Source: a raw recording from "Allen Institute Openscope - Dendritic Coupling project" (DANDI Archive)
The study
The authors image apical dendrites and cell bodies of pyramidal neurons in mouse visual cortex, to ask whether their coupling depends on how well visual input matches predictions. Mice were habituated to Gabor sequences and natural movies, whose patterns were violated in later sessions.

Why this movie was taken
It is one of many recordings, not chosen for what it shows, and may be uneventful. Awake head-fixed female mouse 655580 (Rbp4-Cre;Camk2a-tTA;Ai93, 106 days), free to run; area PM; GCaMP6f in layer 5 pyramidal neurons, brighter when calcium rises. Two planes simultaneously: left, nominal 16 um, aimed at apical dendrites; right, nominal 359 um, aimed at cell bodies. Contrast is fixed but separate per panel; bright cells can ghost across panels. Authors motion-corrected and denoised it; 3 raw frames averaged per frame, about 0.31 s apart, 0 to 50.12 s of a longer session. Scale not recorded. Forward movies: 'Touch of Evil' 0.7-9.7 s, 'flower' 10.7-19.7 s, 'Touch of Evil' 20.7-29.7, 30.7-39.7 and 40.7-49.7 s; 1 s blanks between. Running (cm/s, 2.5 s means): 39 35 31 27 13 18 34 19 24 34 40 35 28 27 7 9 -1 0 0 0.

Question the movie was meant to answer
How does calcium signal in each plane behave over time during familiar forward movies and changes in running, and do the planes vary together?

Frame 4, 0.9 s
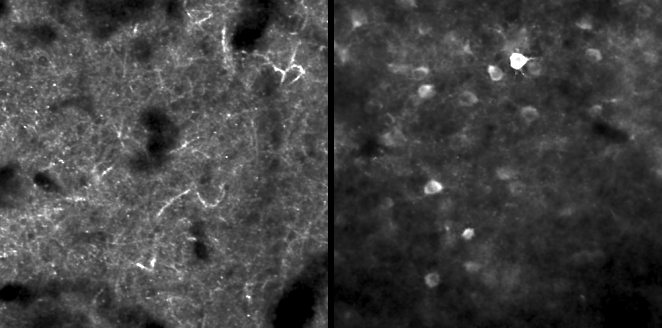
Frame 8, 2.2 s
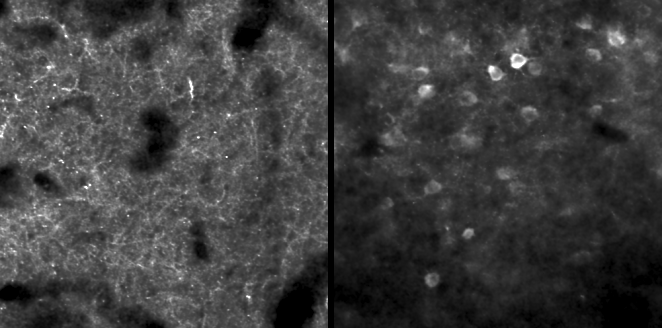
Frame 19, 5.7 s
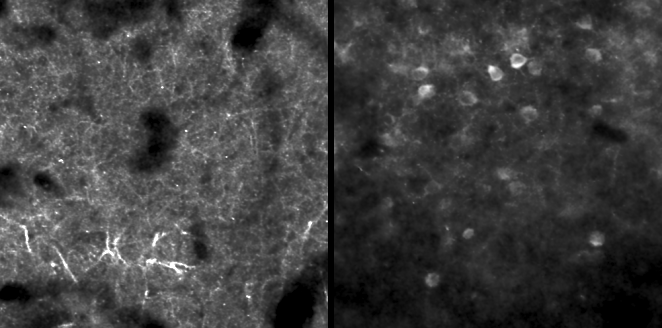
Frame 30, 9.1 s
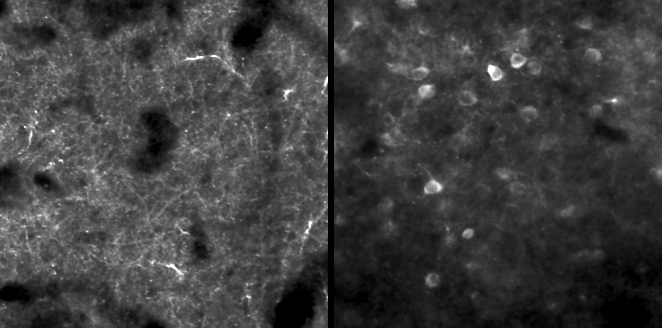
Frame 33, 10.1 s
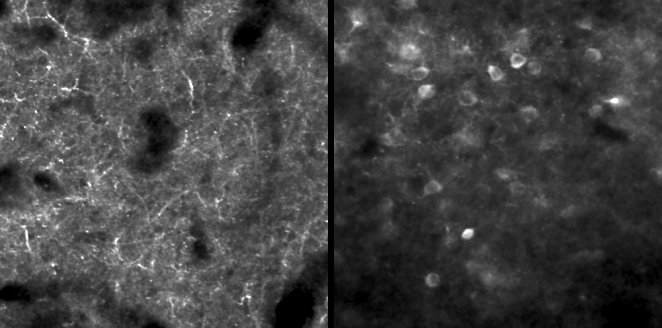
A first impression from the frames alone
Layer 5 tufts and somata repeat an ordered sequence every 10 s across differently titled clips. Seen: the looping fork is active just after the first three onsets (0.9, 11.3, 21.1 s), the neighbour of the first active cell around 5, 15.4 and 25.5 s, and the elongated cell and/or small somata near 8, 18 and 28 s. The middle clip has a different title. Inference: a timing signal reset by clip onset, or learned over habituation, may drive the order more than picture content does. The alternatives are shared luminance or display timing, or a stimulus table that does not match what was shown. Sequence memory is known in visual cortex, but an elapsed-time code in PM layer 5 that also appears in tufts would be notable. Only three cycles are shown here.

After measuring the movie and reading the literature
Repeating brain sequence exposes mismatched movie labels
In one mouse, nerve cells and their upper branches replay the same 10-second sequence three times, but comparison with the next day's recording suggests that the listed film titles and start times do not match the images, so this is probably ordinary film-driven activity rather than an internal clock.

What could not be tested comes first: no photodiode, sync file or full session was available, so a mismatch between films and images is inferred from neural activity in 2 sessions of 1 mouse.

The sequence is real. After the first three listed onsets the same looping fork lights in layer 1 (0.9, 11.0, 21.1 s); small deep somata follow near 8, 18 and 28 s and an elongated cell near 18 and 28 s, not 8. Without choosing cells, 3 of 3 pairs of these cycles match at almost zero lag in both planes; under 1% of circular shifts do as well. That both planes carry it is expected if layer 5 tufts mostly follow their cells (PMC6974354).

Does it ignore film content? The listed titles say yes: clip 2 is 'flower', clips 1 and 3 'Touch of Evil'. But clip 4, also 'Touch of Evil', does not carry it, and clip 5 does only weakly. The same field was imaged a day later and could be registered. Frame-by-frame comparison shows long stripes of similarity and at least three different sequences. A fills the first three cycles and returns next day around 37-47 s. B starts around 28 s in the main movie and 26-27 s next day. C repeats only next day, until 27 s.

Over these two sessions the listed titles do not predict similarity (AUC 0.34-0.53), while the inferred classes separate pairs completely (AUC 1.00, four tests; partly circular, as classes were drawn from the same data with two uncertain slots left out). B arrives about 1.7 s earlier relative to the listed onset on the second day. The next-day change falls inside a listed, unviolated clip; in the main movie it is only 1-2 s early. No shift of 20 s or less gives each sequence one title; larger ones can, but not uniquely.

The best reading is ordinary film-driven activity with mismatched labels. Selecting raw frames by listed time could have made the mismatch in these clips; so could an error in the archive. Which one is unknown. Evidence against: the weak clip 5 match, and slight same-title agreement in one other mouse, rec_15984492; in rec_15985450, running and image may agree in time. The claim is not extended to other mice.

Precise episodes during repeated films (PMC8397750) and movie-fields in AM-PM (PMC10619982) are known. The useful result is a warning: in these two clips, titles should not support conclusions on timing or film selectivity until checked against photodiode and sync file, by finding one offset per session that aligns same-title repeats.

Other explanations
1. Elapsed-time or onset-reset code regardless of film (the reader's reading), about 5%. For: clips 1-3 align despite a title change; 3 of 3 pairs. Against: clip 4 does not follow; three different sequences exist on the same 10-s rhythm; 1.7 s displacement between days; next-day switch 2.4-3.6 s before the listed clip end in most fits. A code that also depends on unrecorded context is not excluded.
2. Shared luminance, cuts or display timing of different films, about 4%. For: would give title-free repeats. Against: clip 4; within-clip switch; separation of A, B and C.
3. Locomotion or arousal, about 3%. For: main-movie running falls from about 35 s and stops near 40 s. Against: running does not repeat over clips 1-3; next day the mouse runs throughout while sequences change and return. Running itself may share the uncertain clock.
4. Motion, crosstalk, frame averaging, denoising or duplicated frames, about 1%. Against: no duplicates, little motion, match across separately recorded days. Averaging 3 frames cannot create 10-20 s repeats.
5. Self-generated 10-s replay, about 2%. Against: lags near 10.1 and 20.2 s and cross-day match of about 10-s stretches.

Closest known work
Nearest: PMC8397750 (opened): V1 layer 2/3 neurons give episodes precise in time during a repeated natural movie, with gain changing over weeks. Same: repeatable, sparse, movie-locked sequences across days. Differs: V1, layer 2/3, no dendrites, GCaMP6s. Left as new if the labels were repaired: the same in PM layer 5 somata and tufts, in 1 mouse over 2 days.
PMC10619982 (opened): 97% of LGN, V1 and AM-PM neurons have movie-fields, during rest or running. Same: movie-locked firing in areas including PM. Differs: Allen Brain Observatory recordings, no tufts, no title comparison.
PMC6974354 (opened): layer 5 tuft and somatic calcium signals are highly coupled in V1. Same: explains why both planes follow the sequence. Differs: gratings and darkness.
PMC10849505 (opened): V1 layer 2/3 after sequence learning; no obvious advantage for decoding elapsed time, but temporally specific activity in gray periods. Closest to the timing idea; differs in area, layer and stimulus.
PMC13496207 (opened): stimulus-evoked kinetics in visual/parietal cortex yield an elapsed-time code, not prediction. Differs: brief stimuli, no movies.
PMC10860604 (opening only): somata versus apical dendrites with violations over days; different question.

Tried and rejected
Slow state change dominated the first pattern correlation; removing clip means fixed it. First jitter script failed, rewritten. Some region boxes were misplaced by the picture header and redrawn. A fixed shift of two list rows fails because sequence edges fall inside listed clips. Running against jitter, sharpness and brightness did not decide the offset in the main movie. Assigning clip 5 of the main movie (D) to A or C failed: weak similarity to both. Reversed clips and other mice gave no clear lines to fix the offset. Offset enumeration leaves several solutions. Edge fits in the left plane disagree with the right for the end of B (43.5 against 38.1 s) and once for its start (28.4 against 26.5 s).

